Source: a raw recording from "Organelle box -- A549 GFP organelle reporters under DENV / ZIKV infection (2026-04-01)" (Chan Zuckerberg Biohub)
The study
Live human lung adenocarcinoma cells (A549), each well carrying one GFP-tagged organelle marker (SEC61B, TOMM20, EEA1 or CLTA), were imaged in 3D every 6 h, uninfected or infected with Dengue or Zika virus. The collection allows organelles and cell form to be compared across these conditions; with this marker there are 18 uninfected, 18 Dengue and 17 Zika fields, from two wells each.

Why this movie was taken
It is one uninfected control field, from well A2, not chosen for what it shows. Left: GFP-SEC61B, marking the endoplasmic reticulum, as a maximum projection that may not span the whole cell depth. Right: label-free phase reconstructed from brightfield, one plane. Both are grey, 0.352 µm per pixel. Four frames, at 0, 6, 12 and 18 h after the first; in infected wells filming began a few hours after virus was added. Contrast is fixed, with gamma 0.7; the brightest parts can saturate. Bleaching, drift and focus are not corrected. No channel reports infection, and the predicted nucleus and membrane channels are not shown. Cells can move, divide or detach unseen between frames. Fields of one well may overlap and are not independent replicates.

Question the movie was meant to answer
Without virus, do the number, shape and arrangement of the cells and the brightness and distribution of the ER marker change over 18 h, and if so how?

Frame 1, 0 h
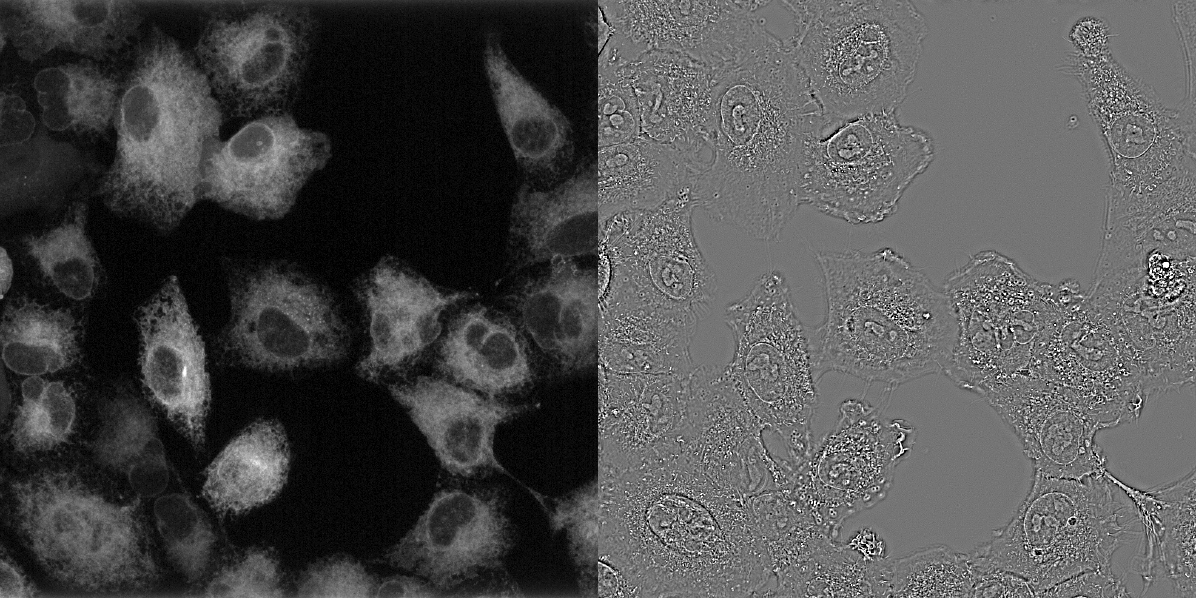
These A549 cells are lung epithelial tumour cells whose endoplasmic reticulum is a single membrane system, running from the nuclear envelope through dense perinuclear ER into a peripheral network. SEC61B is a subunit of the Sec61 translocon, through which new secretory and membrane proteins enter the ER, so its GFP tag outlines that membrane. Dengue and Zika viruses are known to build their replication sites from ER membrane. This uninfected field asks how much the ER and cells change through growth, movement and division alone.

At the start the cells are well spread and subconfluent, in loose groups with bare substrate between them. SEC61B rims dark nuclei, is densest around them and thins into a lacy mesh toward the edges. In the central cell, phase shows a thin margin extending beyond most of the ER signal. Ruffled edges and drawn-out tails suggest motility, though one time point cannot show it. Nuclei with visible nucleoli indicate interphase, and no clear mitotic figure is seen. Marker brightness differs between neighbours, probably through expression and cell thickness. One spindle-shaped cell has an intense streak beside its nucleus, perhaps folded or stacked ER, so local bright spots occur without virus. A few compact granular bodies may be dying cells or debris.

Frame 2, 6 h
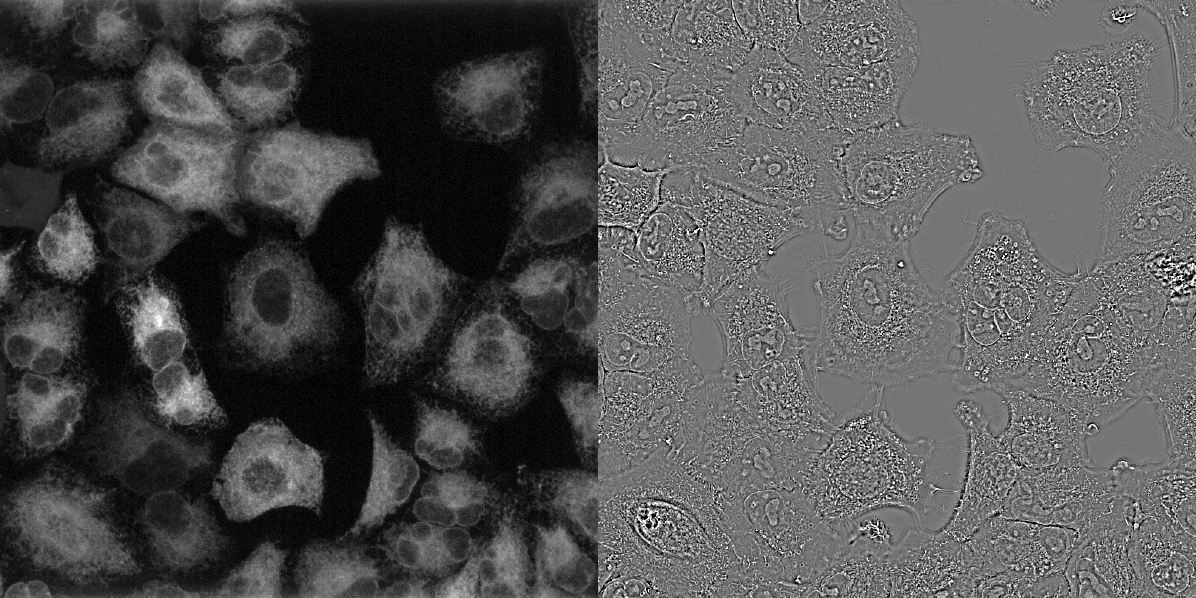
The population is growing: several cells have apparently divided unseen between frames. The clearest is the spindle-shaped cell, replaced by two abutting nuclei with dense SEC61B-marked ER on their outer sides. This mirror arrangement fits new daughters with re-formed nuclear envelopes, though it does not show whether cytokinesis is complete. A bright streak remains on one side, probably an ER fold that was inherited or re-formed, and a small round compartment in the other half may be a micronucleus. The large bright cell toward the upper left has likewise given way to two cells of similar marker level, and close pairs near the upper and lower edges suggest more divisions, but with 6 h gaps lineage is inferred. Bare substrate falls from about a quarter of the field to about 15%.

Other cells remodel without dividing. The central cell keeps its single nucleus and its ER area grows only slightly, but the ER, massed on one side of the nucleus at 0 h, now surrounds it. The compact bright cell below has spread by about a third, thinning its ER and lowering its projected signal; its nucleus now looks mottled without clear nucleoli, perhaps early prophase or only a change of focal plane. The tailed cell at upper right has lost its taper and moved, probably by rear retraction. ER brightness and layout therefore change with division and spreading alone, with no consistent field-wide shift.

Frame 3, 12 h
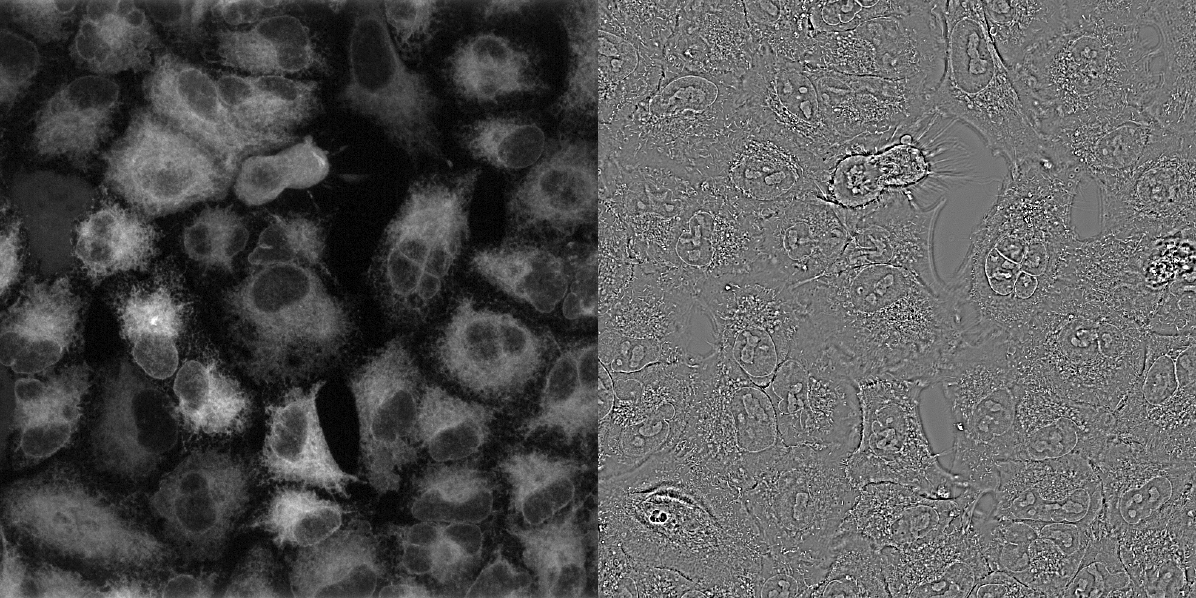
The population keeps proliferating and closes its gaps, leaving only slits of bare substrate. The two halves of the spindle-shaped cell are now separate cells, each with one nucleus and ER massed on its outer side, which supports the division inferred at 6 h; one retains the intense SEC61B streak. The bright cell below centre is replaced by two similarly bright cells, probably its daughters, suggesting that marker level is inherited. Two small, weakly marked cells now fill the gap above the central cell; they may be daughters of the dim cell that stood to its upper left at 6 h, or arrivals.

Above centre, a spread cell has apparently become a compact dumbbell, its retraction fibres still attached to the substrate. It may be rounding up or dividing, but its waist is still about 12 µm wide against lobes of roughly 15 µm and only one nucleus-like area is clear, so this is not late cytokinesis with a narrow bridge, and a contracting or detaching cell is not excluded.

The central cell's ER is again one-sided, now on the opposite side of the nucleus from 0 h, beside a neighbour with a creased nucleus. Farther right, SEC61B-lined partitions divide one cell's nuclear region into several compartments, as they did at 6 h: a multilobed or multinucleate state that arises without virus and has lasted at least one interval. ER remains reticular, with no uniform brightness change.

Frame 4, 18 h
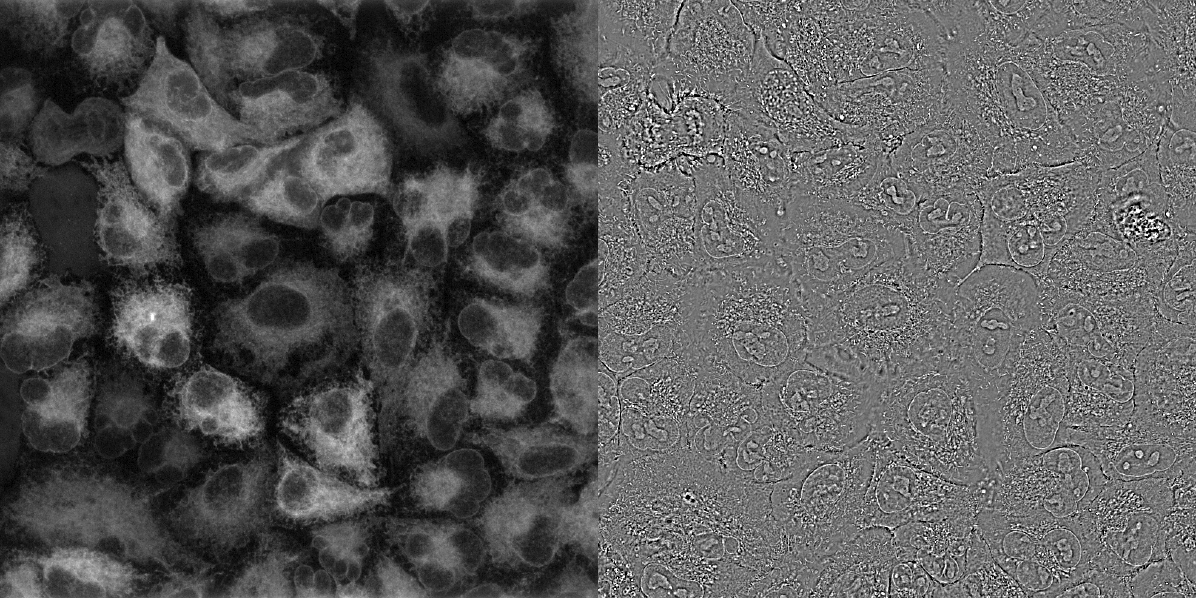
The uninfected cells now form a nearly continuous sheet: division adds cells, while neighbours spread and migrate into the last bare slits. The dumbbell has gone, and bright, well-spread cells occupy its site and the adjoining gap. Re-spreading, probably of daughters after mitosis, fits better than death, although neighbours could have moved in.

Toward the upper left, a dim, compact two-lobed cell is very probably caught in late anaphase or telophase. Phase shows two parallel, chromosome-like bands about 16 µm apart, one in each lobe, and SEC61B is depleted between them, as expected where the spindle midzone keeps ER out; ER lines at least one band, where an envelope may be re-forming. Without a DNA label this remains an inference. At the lower left, a dim cell with one large nucleus has given way to two dim cells, probably another division.

The central cell's ER again lies around most of its nucleus, so the 12 h asymmetry was reversible. In the multicompartment cell, probably the same one shifted slightly, rounded nuclear bodies now sit apart around an ER mass; whether they remain connected is unclear. The compartmented arrangement can therefore reorganise within 6 h. Lobed nuclei also occur elsewhere, perhaps from imperfect mitosis or crowding.

SEC61B stays reticular in most cells, and bright, dim and streaked cells persist. Over 18 h, growth and crowding rearrange ER without an obvious uniform brightness change.

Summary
These uninfected A549 cells grow from loose groups into a nearly continuous sheet, and their ER is reshaped as they divide, spread and move. SEC61B, a translocon subunit, outlines nuclear envelopes, dense perinuclear ER and a thinning peripheral mesh throughout. At 0 h bare substrate separates the groups. By 6 h close nuclear pairs suggest divisions, most clearly where the spindle-shaped cell stood, and the large bright cell toward the upper left has become two; by 12 h the spindle cell's two halves are separate cells with ER massed on their outer sides. Meanwhile, the bright cell below centre spreads by 6 h and is apparently replaced by two similarly bright cells at 12 h. A compact dumbbell with retraction fibres at 12 h has gone by 18 h, and spread cells occupy its site; it may have been a dividing or a contracting cell. The most direct sign of mitosis comes at 18 h, when a two-lobed cell holds two parallel chromosome-like bands with an ER-poor zone between them, very probably late anaphase or telophase. The central cell's ER lies on one side of its nucleus at 0 h, surrounds it at 6 h, masses on the opposite side at 12 h and lies around most of it at 18 h. Proliferation and spreading therefore close the gaps while the ER network is maintained.

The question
The movie answers this in large part. Cell number clearly rises: by eye, cells with an identifiable nucleus number about 25, 37, 45 and 46 at 0, 6, 12 and 18 h, so most of the rise is over by 12 h; division probably contributes most, with some immigration possible and edge cells uncertain. Bare substrate falls from about 27% of the field to 15%, 2% and essentially none, as tails and isolated cells give way to a crowded sheet. SEC61B stays perinuclear and reticular, while individual cells change brightness and ER layout. Total field signal rises by about 60% as the area with clear ER signal grows from about 49% to 83%, but mean signal within that area is nearly flat, so there is more ER-bearing area rather than brighter ER. Two other uninfected fields also lost bare substrate; their mean signal in covered area rose about 5% in one and fell about 14% in the other, so changes of that size occur without virus. Per-cell trends remain unmeasured, and projection, bleaching and focus limit them. Three fields cannot define the control range.

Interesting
1. The spindle-shaped cell's intense SEC61B streak apparently persists in only one daughter, becoming a compact spot by 18 h. It could be a stacked ER domain inherited unequally, or marker aggregation. Weak attraction between fluorescent tags on ER proteins, including Sec61, has been proposed to stack ER, although tag dimerisation does not explain calnexin-induced stacks [PMC2737311]. Persistence is fairly convincing; identity is uncertain. Minute-scale tracking, correlative electron microscopy and staining for endogenous ER proteins would test this.

2. Some nuclei are lobed or divided by SEC61B-lined partitions, most strikingly in the right-of-centre cell at 6 and 12 h, whose compartments then sit apart at 18 h. Lobed or multiple nuclei also occur in another uninfected field. They could reflect imperfect mitosis, envelope folding or crowding. The shapes are clear, their origin is not. DNA and lamin imaging in 3D, with lineage tracking at different densities, could separate these causes.

3. A very dim, smooth cell at the left edge persists from 0 to 18 h without an ER mesh. Phase shows its granular cytoplasm and a nucleus with nucleoli, so it is a cell in focus, yet its faint signal is about as strong over the nucleus as over the cytoplasm. A similar smooth, dim group appears in another field of the same well. These cells have probably lost or never carried tagged SEC61B, leaving autofluorescence or free GFP. Anti-GFP and endogenous SEC61B staining would tell; such cells should be left out of ER brightness comparisons.

